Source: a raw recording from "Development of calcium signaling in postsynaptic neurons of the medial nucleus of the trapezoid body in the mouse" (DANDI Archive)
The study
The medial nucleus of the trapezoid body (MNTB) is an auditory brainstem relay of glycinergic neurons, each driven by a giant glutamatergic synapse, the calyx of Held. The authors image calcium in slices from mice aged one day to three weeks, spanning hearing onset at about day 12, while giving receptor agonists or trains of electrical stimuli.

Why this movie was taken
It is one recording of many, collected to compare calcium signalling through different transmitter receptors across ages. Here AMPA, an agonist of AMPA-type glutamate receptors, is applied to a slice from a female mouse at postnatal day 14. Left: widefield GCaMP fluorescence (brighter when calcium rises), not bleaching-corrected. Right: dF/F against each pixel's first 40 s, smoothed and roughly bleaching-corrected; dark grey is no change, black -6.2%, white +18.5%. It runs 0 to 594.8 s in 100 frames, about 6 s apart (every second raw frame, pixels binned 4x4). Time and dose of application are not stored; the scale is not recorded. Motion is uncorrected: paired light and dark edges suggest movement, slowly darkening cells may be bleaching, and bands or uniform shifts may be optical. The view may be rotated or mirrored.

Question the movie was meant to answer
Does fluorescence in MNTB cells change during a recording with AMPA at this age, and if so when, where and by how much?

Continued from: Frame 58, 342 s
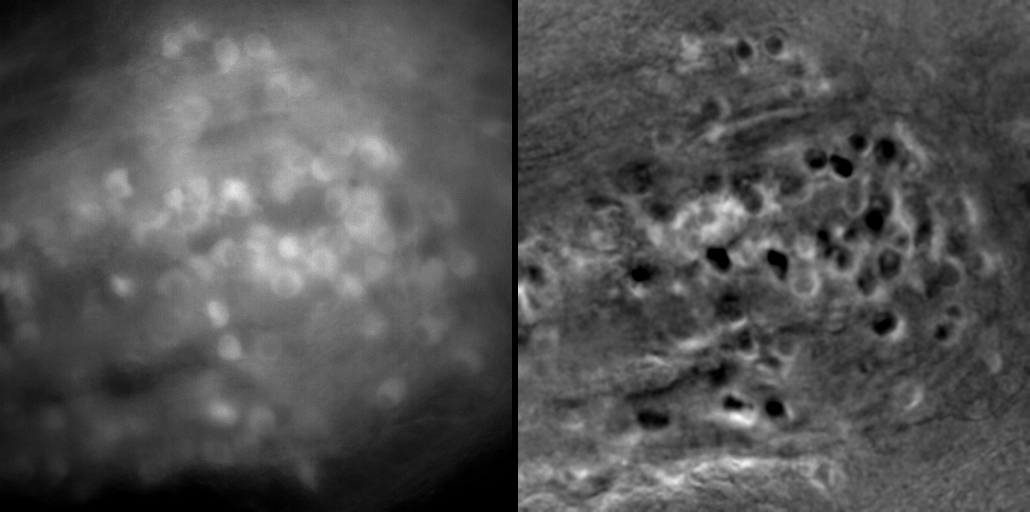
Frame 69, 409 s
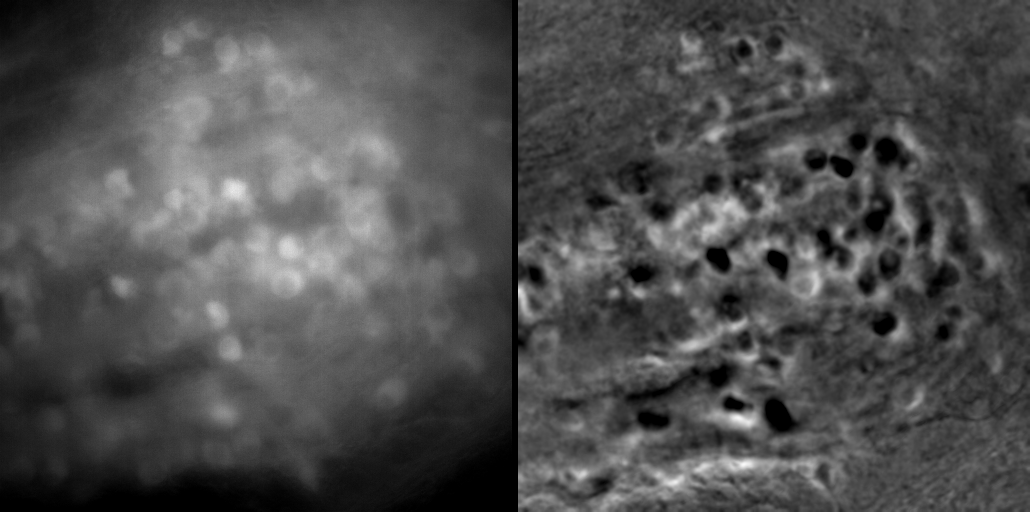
Calcium signals in the MNTB are still running down, and one probable principal neuron near the lower margin now loses fluorescence across its whole cell body. At 342 s it has a dark centre with a light crescent and is still a distinct round soma in raw GCaMP. From about 354 s the dark area spreads over that crescent, and by 385-397 s it fills the soma, which sinks into the haze in raw GCaMP. The cell loses about 12% of its local signal by 409 s, while a neighbouring dark body loses about 3%, so slice drift or a shared optical change explains this poorly. Calcium clearance may contribute, but a drop well below baseline suggests lost or diluted GCaMP signal. The cell may be leaking indicator through a damaged membrane, swelling or acidifying, or leaving focus on its own; its death is not shown.

A rimmed soma at the far edge also darkens inside, more slowly, and the far-side group keeps dimming in raw GCaMP. The middle-left patch stays raised above its surroundings. One rimmed soma near the centre brightens by about 3% inside while nearby tissue hardly changes, a possible small late calcium rise, but no coordinated new response appears.

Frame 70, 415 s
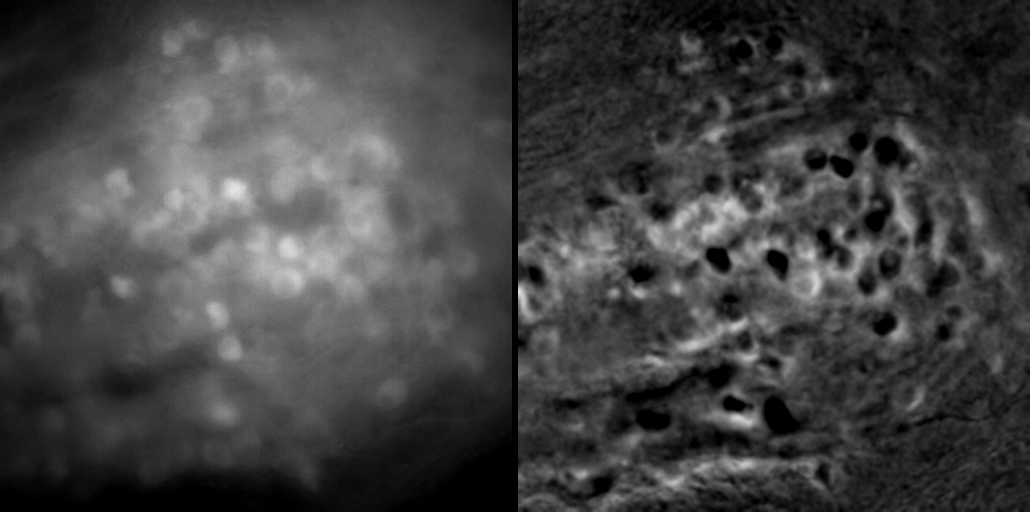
The MNTB neurons show no new calcium event in this 6 s step. Relative fluorescence falls by roughly 4% in the tissue above and below the cell-rich middle, cells and nearly empty margins alike, while the middle itself hardly changes. Calcium clearance should not follow straight bands that ignore anatomy, and the same flanking regions brightened together earlier, so this is probably the optical disturbance again, now with the opposite sign.

The cellular pattern is otherwise preserved. The middle-left patch and the rimmed soma near the centre stay raised, so any residual calcium load or swelling there persists. The soma near the lower margin that lost its fluorescence by 397 s does not recover, which fits a lasting loss of indicator signal or focus better than a brief calcium dip. Its dark area looks larger, as do those of neighbours, but their surroundings have dimmed too, so this does not show further loss or enlargement.

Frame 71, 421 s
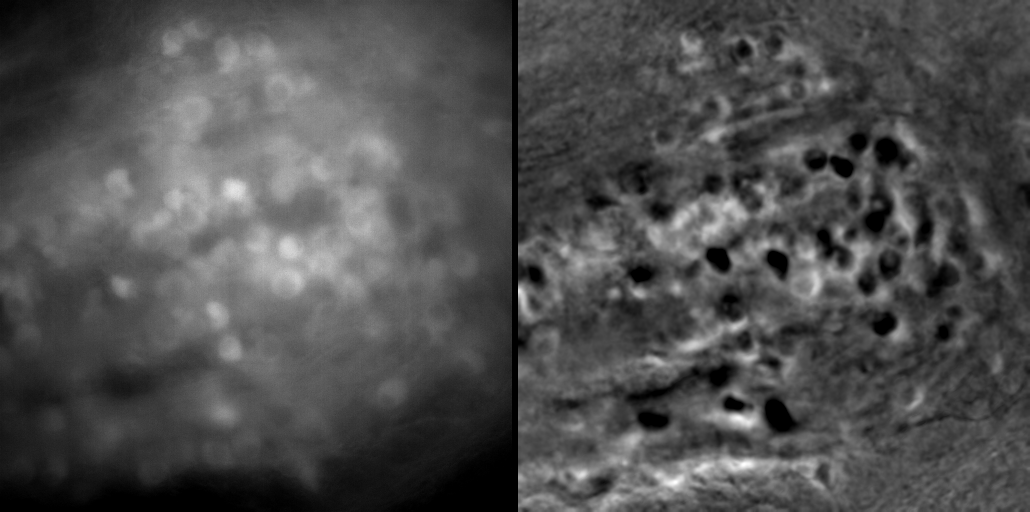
The MNTB neurons show no calcium event in this step. The tissue above and below the cell-rich middle regains the roughly 4% it lost at 415 s, in somata, neuropil and nearly empty margins alike, while the middle hardly changes. A dip that reverses within about 6 s along the same anatomy-blind bands strongly supports the optical reading; neither calcium clearance nor renewed entry is needed to explain it.

The return also separates lasting cell changes from that disturbance. Dark areas of the lower somata shrink back as their surroundings lighten, so most of their apparent growth at 415 s was not swelling or further indicator loss. The soma near the lower margin nevertheless stays dark throughout its body, consistent with a persistent loss of indicator signal or focus. The middle-left patch and the rimmed soma near the centre remain raised without growing, so any residual calcium load or swelling there is holding steady.

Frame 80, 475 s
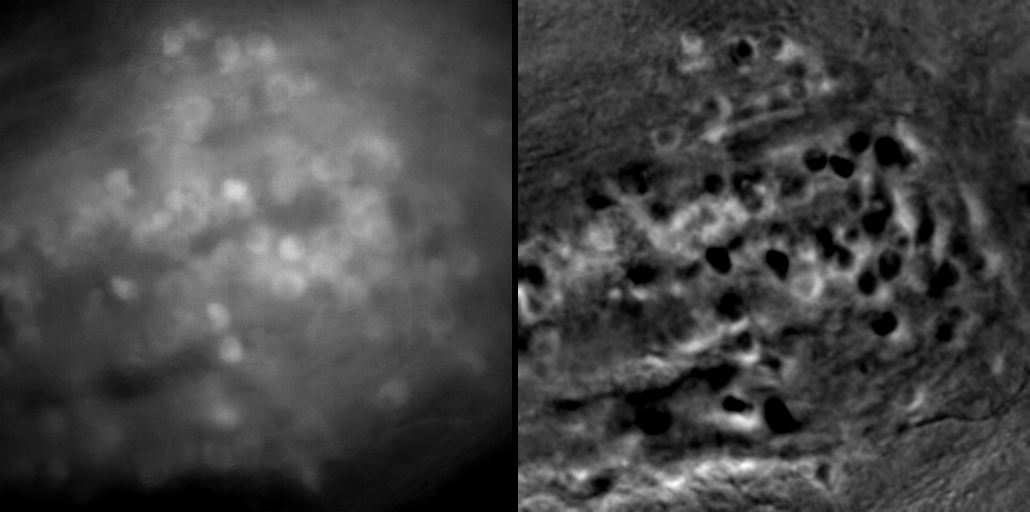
The MNTB neurons show no new coordinated calcium response, but a second probable soma near the lower margin now loses its fluorescence. Its flat-topped dark region rounds out step by step from about 427 s and nearly triples in area by 475 s as the local signal falls about 10%, and the dark strand beside it thickens. The tissue as a whole dims only about 1%, and the neighbour that darkened earlier loses about 3%, so shared dimming explains only part. Local swelling or tissue deformation, loss of indicator signal or a focus change are likelier than calcium clearance, since the signal is already well below baseline. Two neighbouring cells failing one after the other makes leak or swelling a reasonable guess, but nothing here tests it.

The middle-left patch remains raised. From about 445 s a thin light process gradually emerges, joining it obliquely from above. Calcium may be rising in a dendrite, axon or glial process there, though the slice is still drifting slowly and could expose it. A cell near the upper edge stands out slightly more because its surroundings dim, which is too little to count as a whole-soma response. Far-side somata darken a little further, with no sign of recovery to baseline.

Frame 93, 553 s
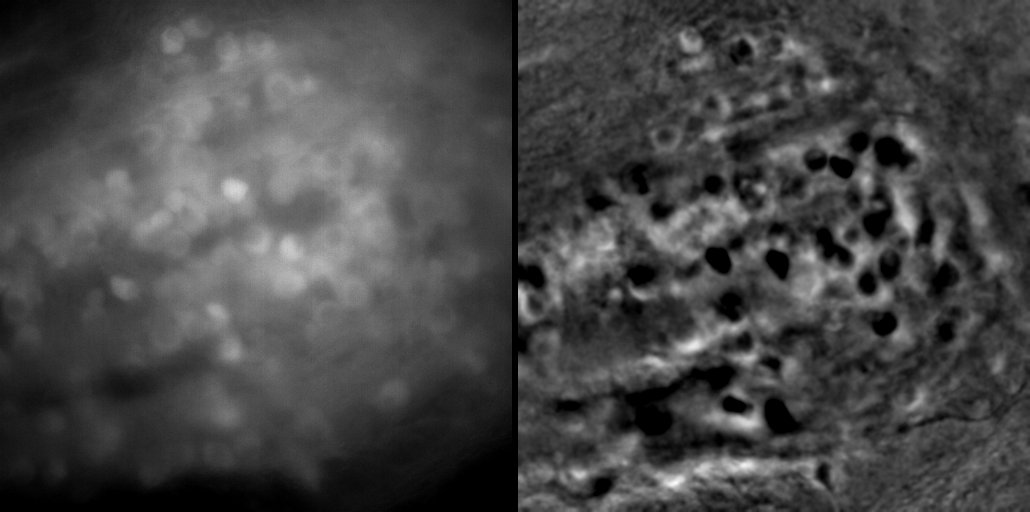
The MNTB neurons are in a slow late phase, with no new coordinated calcium rise. The rimmed soma near the centre loses its bright edge because its interior fills in: the inside gains about 1% after 517 s and by 553 s the whole cell stands about 4% above its surroundings, slightly more than before. Its small late signal therefore persists, as a lasting calcium load or as blur of the rim with a change in focus. The middle-left patch holds its excess over nearby tissue, while its oblique process fades. Much of that fading accompanies a small backward jump of the slice at 523 s, so a structure moving through view is likelier than a brief calcium rise.

The cell near the upper edge fills in a little further relative to its surroundings. In raw GCaMP it merely dims less than they do, so a small local calcium rise is possible but unproven. Tissue between the far-side somata lightens slightly while the dark bodies persist. Several somata in raw GCaMP stand out less from the haze, consistent with lasting loss of indicator signal, swelling or defocus. Nothing shows these cells recovering toward baseline. The lower-margin somata have stopped darkening since about 490-520 s.

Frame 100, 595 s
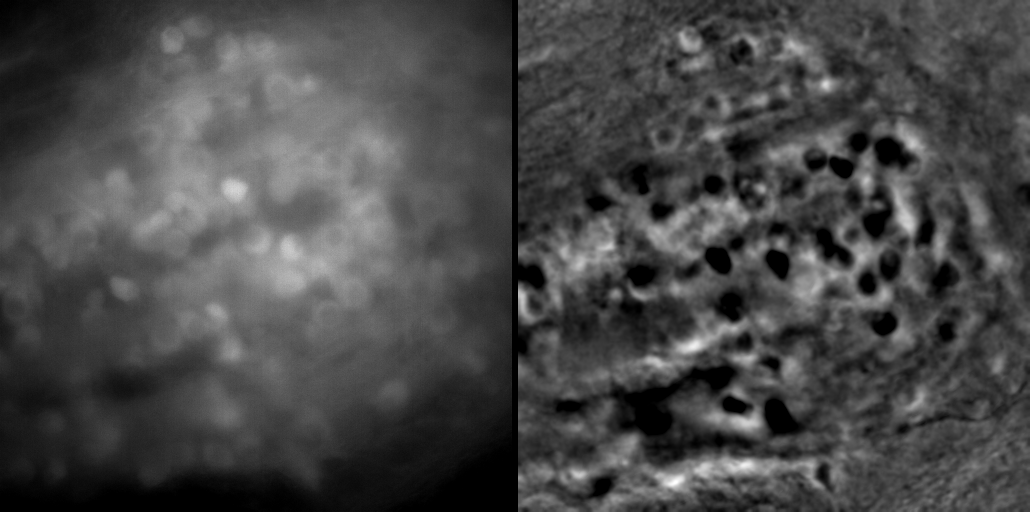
The MNTB neurons have settled into a nearly stationary late state, with no new calcium rise through 595 s. Dark far-side somata keep their outlines, the lower-margin somata stay dark, and the cell near the upper edge holds its modest brightness. The middle-left patch still stands about 4% above its surroundings, so a small lasting calcium load or swelling there remains possible.

Over the recording, the neurons responded in order across the nucleus: half of the rise was reached at about 157 s in the middle-left, 173-176 s in the far-side cluster and 187-205 s at the far border. Responding somata peaked roughly 8-14% above their pre-response level and the tissue around them mostly 4-10%; both faded after about 234 s. This fits AMPA spreading through the slice and depolarising cells and neuropil, although the unknown application time leaves that cause inferred.

The final dark somata show no return to baseline. With the slice drift removed, somata still end about 11% below their pre-response level, against about 5% for the tissue beside them, so displacement alone does not explain it. In-focus cells bleaching faster than the haze probably contributes, as may swelling or defocus, so neither their final calcium level nor injury can be judged.

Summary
MNTB principal neurons are glycinergic relay cells, each normally driven by a calyx of Held. Applied AMPA bypasses the calyx. In other work, the resulting depolarisation opens voltage-gated calcium channels, and calcium also enters through receptors lacking GluA2, while buffers and pumps limit the rise.

The neurons showed no credible calcium response for about 150 s; the changes before then fit slice movement, focus drift or optical bands. By 156 s several somata in the middle-left brightened across their bodies, and at 162 s the rise became tissue-wide, strongest toward the near lateral side. The middle-left cells then held a plateau to about 230 s while far-side neurons climbed to 198-216 s and far-border cells to about 234-258 s. Tissue fluorescence peaked between 216 and 234 s and then declined. Clearance probably came to outpace entry, perhaps through receptor desensitisation, channel inactivation or drug washout.

After about 300 s most somata dimmed, many below baseline. Two near the lower margin lost fluorescence across their bodies, one from about 354 to 409 s and the other from about 427 to 490 s. A middle-left patch stayed raised above its surroundings. Many somata were still dark at 595 s.

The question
The movie answers this mostly. Fluorescence does rise in most MNTB cells that can be followed and in the tissue between them: half of the rise is reached at about 157 s in the middle-left, 173-176 s in the far-side cluster and 187-205 s at the far border. Responding somata peak roughly 8-14% above their level just before the response. The surrounding tissue rises mostly 4-10%, so the part specific to each soma is often only a few per cent. Flanking optical bands add up to about 5% above and below the nucleus, as the drops at 306 and 415 s showed, but hardly affect its middle.

AMPA is the likely cause, but without an application time or vehicle control it remains inferred. Four other AMPA recordings, from other animals aged 13 to 21 days, also begin to rise between about 130 and 200 s, which fits a similar wash-in. An NMDA recording from the same animal rises from about 180 s, by only about 5%, so timing alone does not identify the receptor. Drift, focus change and bleaching leave exact amplitudes, weak responders and the late darkening unresolved.

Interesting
First, response onsets were staggered by about 50 s across the nucleus, in order from the near lateral to the far side. Uneven drug access is likeliest (moderate to high confidence); differences in receptors or excitability along the tonotopic axis are possible (low). Co-applying a dye with AMPA, reversing the flow and blocking action potentials would separate these.

Second, several somata that were brightest at 0 s rose only about 4-8% once drift is removed, less than the haze around some of them, so they looked dark beside dimmer responders. High indicator load may buffer calcium, or these cells may be unhealthy with GCaMP already near saturation; faster bleaching or defocus could mimic this (low to moderate confidence). Test with a ratiometric indicator, a nuclear marker and a maximal calcium challenge.

Third, responders developed dark centres with light rims, and somata ended about 11% below their pre-response level, against about 5% beside them, with drift removed. Two other AMPA slices ended similarly dark but two did not, nor did the NMDA recording. Rims could show swelling or GCaMP excluded from nuclei; lasting darkness could reflect bleaching, defocus, acidification or leak. Excitotoxic injury is only a guess (low confidence). Test with z-stacks, a calcium-insensitive fluorophore, propidium iodide and vehicle or AMPA-receptor-blocker controls.

